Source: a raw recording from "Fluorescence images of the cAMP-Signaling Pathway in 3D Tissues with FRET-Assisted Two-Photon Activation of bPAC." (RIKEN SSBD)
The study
2pabPAC fuses the light-activated adenylyl cyclase bPAC to mTFP1, which absorbs two-photon light and passes the energy to bPAC by FRET, so that cAMP production can be aimed at chosen cells in 3D tissue. PKA activity is read with the FRET sensor Booster-PKA in MDCK cysts and in the liver of sensor-transgenic mice.

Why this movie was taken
It is one of several control recordings with the Y72L mutant, inferred to disable mTFP1; others use intact 2pabPAC or none. Mouse hepatocytes (in vivo, inferred) are imaged with two-photon light at 1040 nm. Left: sensor brightness (grey). Right: smoothed acceptor/donor ratio over the baseline median, shaded by brightness, from blue (0.85) through cyan, green and yellow to red (1.45 or more); higher means more PKA activity. The 17 frames hold three 5-frame runs, every 30 s: baseline (0-120 s), after local two-photon stimulation of 3 cells (423-543 s), and after whole-field one-photon light, inferred to be a mercury lamp (604-724 s). Frames 6 and 12 are black and mark the pauses, when light was presumably given; exact times, doses and targets are unknown. Each image averages 5 planes 2 µm apart; 0.530 µm/pixel. Motion and bleaching are uncorrected, so the ratio may drift.

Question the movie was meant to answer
With the Y72L mutant, does PKA activity change after local two-photon or whole-field one-photon light, and if so, where?

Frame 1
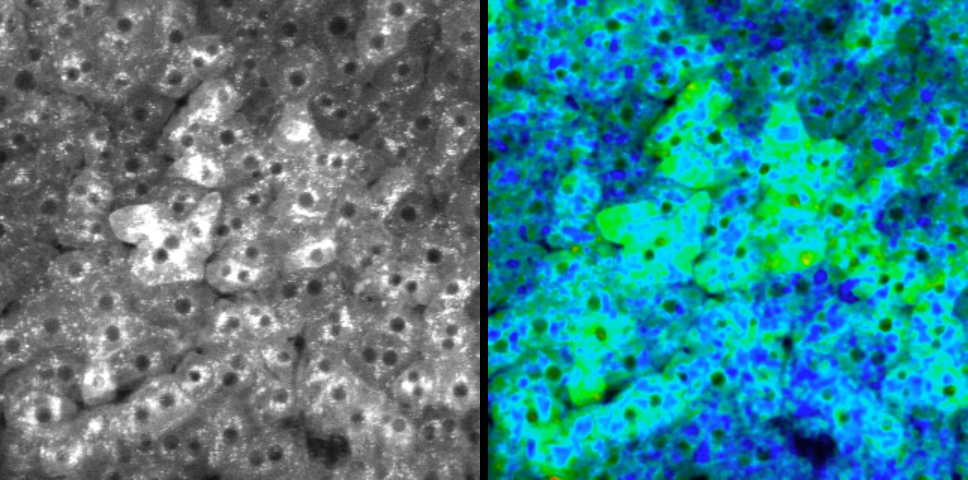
These are hepatocytes, inferred to be in the liver of a living mouse, packed into plates with one or two round nuclei each. The nuclei stand out as dark discs because the PKA sensor is mostly cytosolic, and narrow dark clefts between cells are probably sinusoids. The bright cytoplasmic grains may be sensor aggregates or autofluorescent lysosomes.

Normally, glucagon raises cAMP in hepatocytes. cAMP frees PKA's catalytic subunits, which drive glycogen breakdown and glucose output. Here bPAC replaces the hormone: its flavin-binding domain absorbs blue light and switches on the cyclase. In intact 2pabPAC, mTFP1 serves as the two-photon antenna. Y72L should disable that antenna while sparing bPAC, so local two-photon light should do little and direct one-photon light should still raise PKA activity in cells carrying the construct. The frame does not show which cells carry it.

Before any stimulation, most of the tissue reads low to middling on the PKA scale, as expected for unstimulated cells. A central cluster with abundant sensor, and some neighbours, read modestly higher. That could be a real difference in basal PKA activity, but sensor level or autofluorescence could also shift the ratio, so each cell's own baseline is the best reference for later changes.

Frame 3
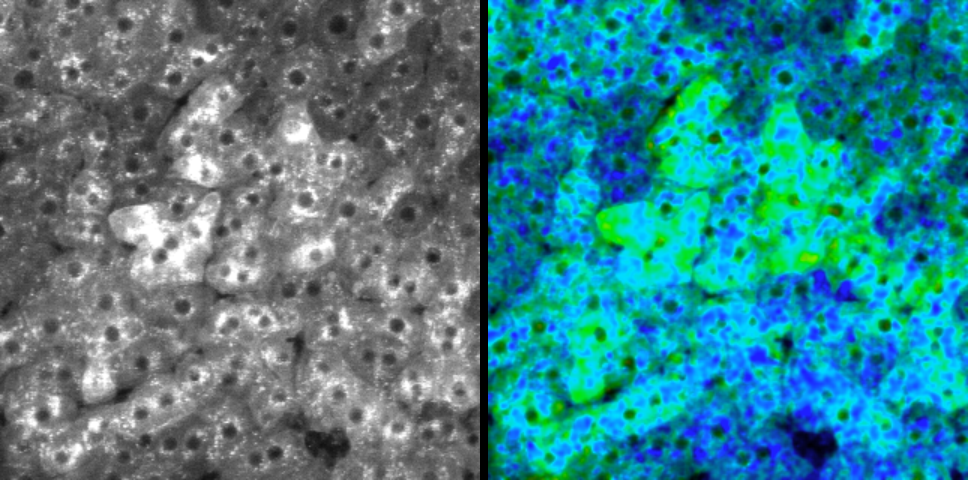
The hepatocytes hold their resting PKA activity through these three images, about 60 s by the 30-s run timing. No cell or group of cells climbs or falls steadily, and the small ratio patches that come and go are no larger than the flicker between images. A flat sensor reading at rest probably reflects a balance: basal cyclases making cAMP against phosphodiesterases breaking it down, and PKA phosphorylating the sensor against phosphatases reversing it.

The differences between cells persist too. The sensor-rich central cluster stays modestly higher, by about 0.06 on the ratio scale, than the cells just below it, so these are lasting properties of each cell rather than passing cAMP pulses. They still cannot be read as true PKA differences.

Repeated 1040 nm imaging has not visibly raised PKA activity, which suggests that the scan itself neither drives the cyclase noticeably nor stresses the cells into a cAMP response. Slight tissue movement, probably from breathing or pulse, shifts fine detail and makes single-grain changes unreliable.

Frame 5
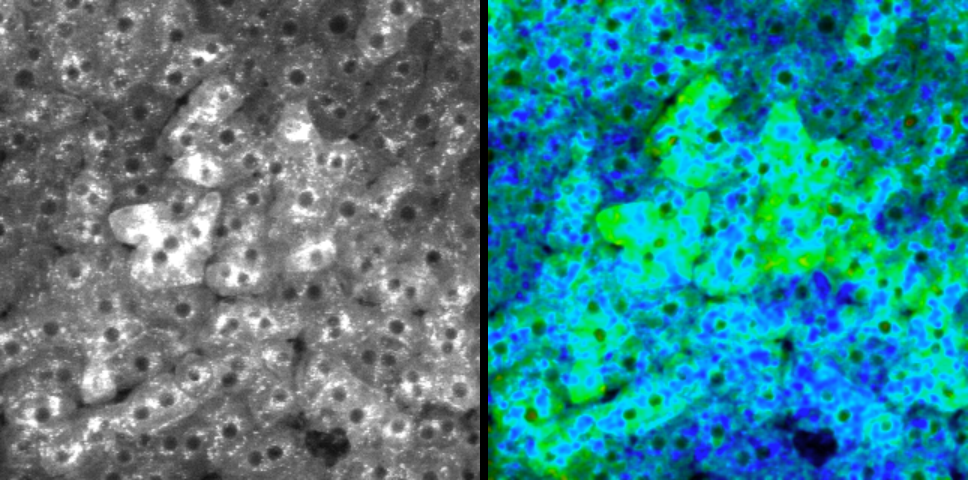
The hepatocytes are still at rest, and their PKA activity does not visibly change. This is the fifth and last baseline image, so no stimulating light has yet been given. Because the runs were taken every 30 s, it falls at about 120 s rather than the labelled 181 s.

The sensor-rich cluster keeps its modestly higher ratio and the cells just below it stay low, which supports lasting differences between cells over passing cAMP pulses. Nuclei read slightly above the surrounding cytoplasm throughout the baseline, with brighter specks that come and go. Nuclei hold little sensor, so their ratio is noisier and more exposed to background or light from above and below, and the offset is probably not nuclear PKA activity.

With no obvious shift across the tissue, bleaching and slow drift look small so far. A convincing response to the coming two-photon light should exceed this flicker, persist across images and follow cell outlines.

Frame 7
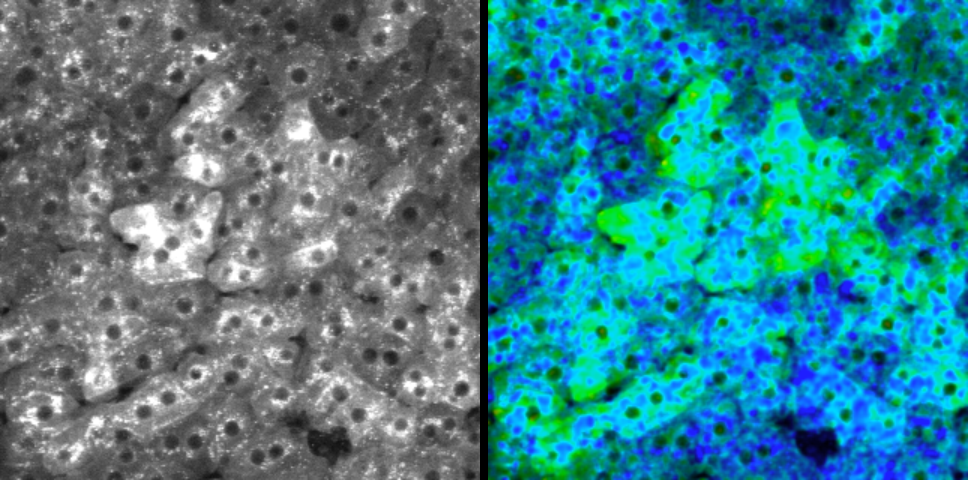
The hepatocytes show no clear PKA response in this first image after the local two-photon stimulation. By the run timing it falls at about 423 s, roughly five minutes after the last baseline image. No trio of cells has risen above its own baseline: the sensor-rich cluster keeps its modestly higher ratio, the cells just below it stay low, and the small patches that differ match the earlier flicker. Nuclei and clefts have shifted slightly, so the tissue has moved a little and some fine differences come from a new optical section.

This fits Y72L disabling the mTFP1 antenna, so that too little two-photon energy reaches bPAC to raise cAMP. It is not proof: the targets and dose are unknown, and a brief response could have faded during the pause as bPAC switched off in the dark and phosphodiesterases cleared cAMP. The frames also do not yet show that these cells carry working bPAC, which the one-photon light should test.

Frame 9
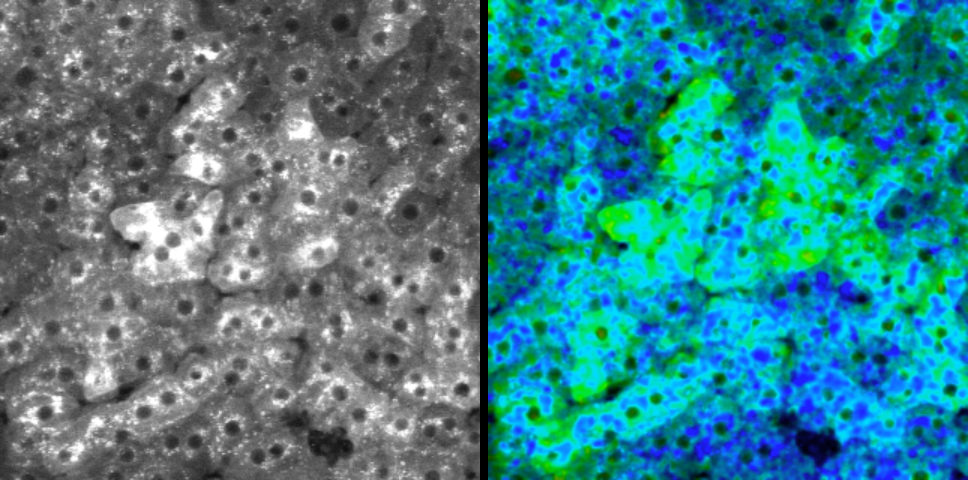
The hepatocytes stay at their resting PKA activity through the minute after the first post-stimulation image (by the run timing, about 423 to 483 s). No three cells climb or decay, either of which would mark a local response. The slightly higher patches along the edges of the sensor-rich cells were already there at baseline, in the same places and at about the same level, so they are standing features of these cells rather than new PKA activity. The low cells below the cluster stay low.

This makes a slowly building response less likely. Hepatocytes carry connexin 32 and connexin 26, and gap junctions pass cAMP in other work (PMC3887319), so strong production in a few cells might also have raised their neighbours; no such halo appears. A brief rise that ended before the first image of this run remains possible.

The steadiness fits cyclase activity too low to outpace phosphodiesterases, as expected if Y72L breaks the antenna. It would look the same if these cells lacked working bPAC.

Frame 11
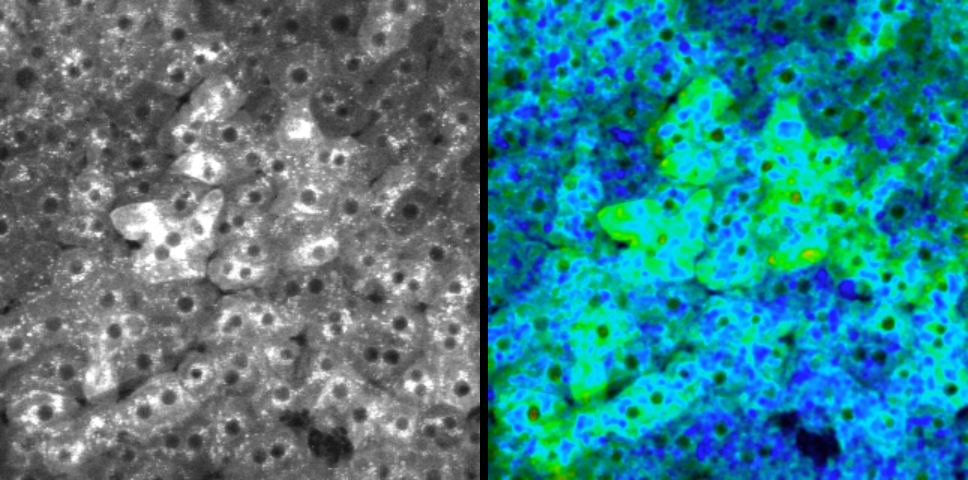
The hepatocytes end the run after local two-photon stimulation much as they began it: no set of three cells has raised its PKA activity, and the low cells below the sensor-rich cluster remain low. By the run timing this is the fifth and last image, at about 543 s, so any response still building through these two minutes should have shown.

Two small features deserve caution. The higher patch at the cluster's lower margin gains slightly over these three images, but it was present at baseline and stays close to its baseline range. It covers only part of one bright cell and has no halo, whereas bPAC-made cAMP should spread through the cell, so it is probably not a bPAC response. A dim area toward the upper right also reads about 0.02 higher than at baseline, spread over many cells; slow drift or uneven bleaching is likelier than a response in three targeted cells.

Overall this still favours a disabled antenna. In a recording with intact 2pabPAC, taken after a pause of similar length, a cluster of cells arrived about 0.2 above its baseline and was still raised two minutes later; nothing like that appears here. Stimulation times and doses may differ, and whether these cells carry working bPAC awaits the one-photon light.

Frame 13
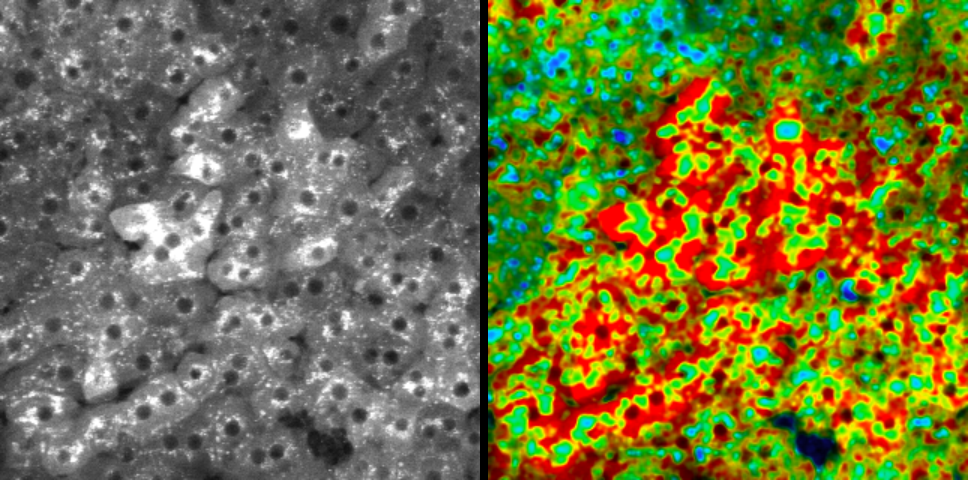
The hepatocytes now show a strong, widespread rise in PKA activity, in the first image after the whole-field one-photon light (about 604 s by the run timing, a minute after the previous image). The typical ratio climbs from about 0.98 to 1.29, and nearly the whole field rises. The sensor-rich cluster reads highest and saturates the scale in much of its cytoplasm, but the formerly low cells below it rise by at least as much as the cluster's visible rise, about 0.3 above their own baseline. The cluster's higher reading therefore need not mean a larger response; saturation hides its true peak. The likely cause is bPAC's flavin absorbing blue light directly: cAMP builds up and releases PKA's catalytic subunits. In the recording without 2pabPAC, the same step moved the ratio by only about 0.03, so a lamp effect on the sensor is a minor part at most. Working bPAC is thus probably present here, making the earlier silence better evidence that Y72L breaks the two-photon antenna.

The top and left rise less, by about 0.2, perhaps from less bPAC or light; cAMP passing through gap junctions could also blur which cells made it. Islands of lower ratio among the responding cytoplasm often match bright grains, supporting aggregates or autofluorescence that respond poorly to PKA.

Cell shape is unchanged and sensor brightness falls only about 5% on the display, so gross movement is not the cause.

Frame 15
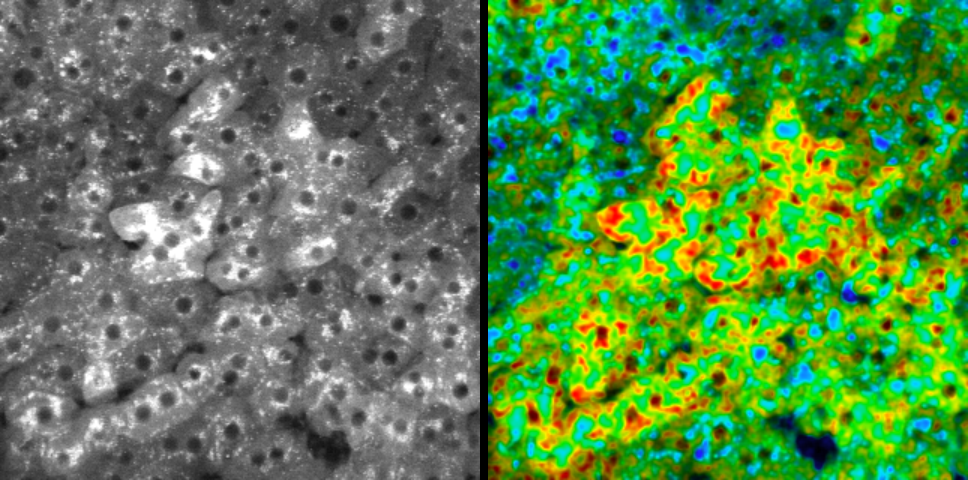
The hepatocytes are now switching PKA signalling back off. Within about a minute (604 to 664 s by the run timing), the sensor-rich cluster drops from saturating the scale to patches of moderately high ratio, and the cells below it fall too. Across the field, about a third of the rise is lost in this minute, at a fairly even pace in its two halves; saturation may hide some of the cluster's early loss.

With the light presumably off, bPAC shuts down in the dark: in neurons, cAMP-gated currents driven by a brief bPAC flash halve in about 10 s (PMC8522238). Phosphodiesterases then probably clear the cAMP, PKA's regulatory subunits recapture the catalytic ones, and phosphatases strip the sensor, which could be the slower step.

The fall argues against permanent bleaching as the whole cause. Reversible photoswitching of the sensor is also unlikely to explain it, because the recording without the construct shows only a small step after the lamp, which hardly decays. The weakly responding top and upper-left cells decline rather than rise late, so no cAMP wave visibly spreads into them. The cluster still reads above the cells below it, as it did at baseline; its rise above its own baseline is no larger than theirs.

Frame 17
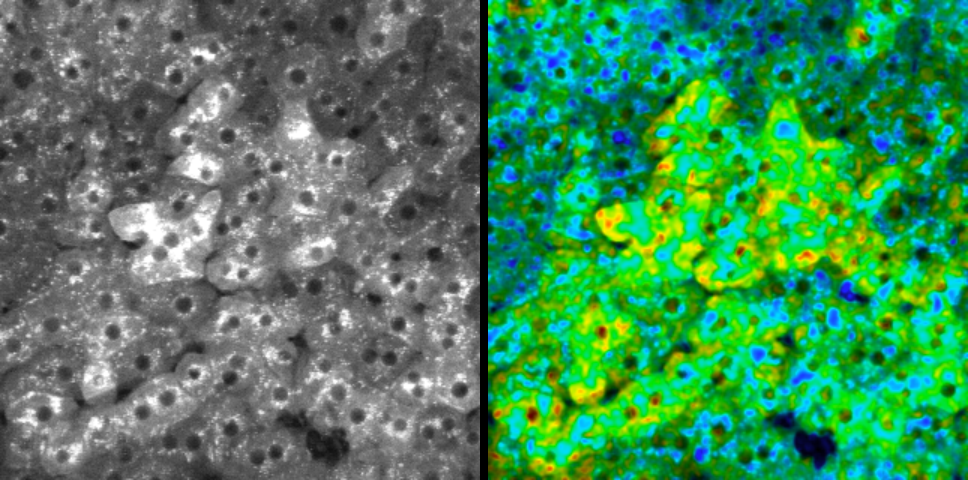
The hepatocytes are returning toward resting PKA signalling but have not reached it two minutes after the first post-lamp image: about 40% of the rise remains on average. The fall continued through this last minute and slowed slightly, with the average excess halving about every 85 s, as expected when bPAC is off and phosphodiesterases and phosphatases work through a shrinking pool of cAMP and phosphorylated sensor. The cells below the sensor-rich cluster and the cluster itself both stay about 0.12-0.14 above their own baselines, while the weakly responding top is closest to rest. An incomplete recovery is plausible: in neurons, this sensor took about 10 min to return after a flash of a related membrane-anchored cyclase (PMC8522238). Cell shape and sensor brightness are largely preserved, so the cells show no obvious damage.

In this Y72L recording, PKA activity rose after one-photon light, broadly but unevenly, with no clear response to local two-photon light. At this decay rate, a response early in the five-minute two-photon pause could have faded before imaging resumed. Against that, an intact 2pabPAC recording with a pause of similar length still showed a clear local rise. The comparison supports a disabled antenna, although exact stimulation times and doses are unknown.

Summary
In these hepatocytes, cAMP releases PKA's catalytic subunits, which act on the sensor, while phosphodiesterases and phosphatases oppose them. bPAC should make cAMP when light excites its flavin, and Y72L is meant to remove only its two-photon antenna. Through baseline (0-120 s), PKA activity was steady, with a central sensor-rich cluster reading modestly higher than its neighbours. After local two-photon stimulation (423-543 s), no three cells rose and no halo formed. At 604 s, the first image after one-photon light, the typical ratio had climbed from 0.98 to 1.29. The cluster read highest and saturated the scale in places, but the cells below it rose by at least as much as could be measured in the cluster; the top and left rose less. The rise then fell by half about every 85 s, as expected if bPAC switches off in the dark and cAMP is cleared. At 724 s about 40% of it remained, in the cluster and the cells below it alike. Cell shape and sensor brightness were largely preserved.

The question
Largely answered. With Y72L, local two-photon light left no detectable PKA change: the images from 423 to 543 s (labelled 272 to 452 s) resemble baseline. Two intact 2pabPAC recordings showed clear local rises at this stage, one after a pause of similar length. Whole-field one-photon light was followed by a broad, uneven rise at 604 s (labelled 543 s), about 0.3 in the centre and lower tissue and 0.2 at the top and left, which had partly reversed by 724 s. A construct-free recording stepped by only about 0.03, with little decay, so a lamp effect on the sensor cannot explain most of it. This fits bPAC that works without its antenna. However, targets, times and doses are unknown, and a brief or very weak two-photon response could have faded in the unimaged pause.

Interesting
1. A sensor-rich cell near the upper right rose by about 0.28 at 604 s, against about 0.2 in the dimmer cells on either side, although tissue below it rose nearly as much. Cells may differ in bPAC level or phosphodiesterase activity, and gap junctions may not equalise them; uneven sensor quality could also contribute. Confidence is moderate for the difference, low for the cause. Test: measure bPAC per cell, then repeat with forskolin and a gap-junction blocker.
2. Recovery was incomplete at 724 s over most of the tissue. Slow sensor dephosphorylation or residual cAMP is likely; in neurons the same sensor took about 10 min to recover after a flash of a related cyclase (PMC8522238). A small lasting lamp effect, as in the construct-free recording, could add to it. Confidence is moderate. Test: image longer, with a cAMP sensor, and with phosphodiesterase and phosphatase inhibitors.
3. The bright core of the cell at the cluster's upper tip rose by only about 0.13 at 604 s while its surroundings rose by about 0.3, and many grain-rich areas also lagged. Sensor aggregates, autofluorescent lysosomes or detector saturation seem likelier than PKA-free zones. Confidence is moderate. Test: use lysosome markers, sensor-free liver and a phospho-dead sensor, at lower detector gain.

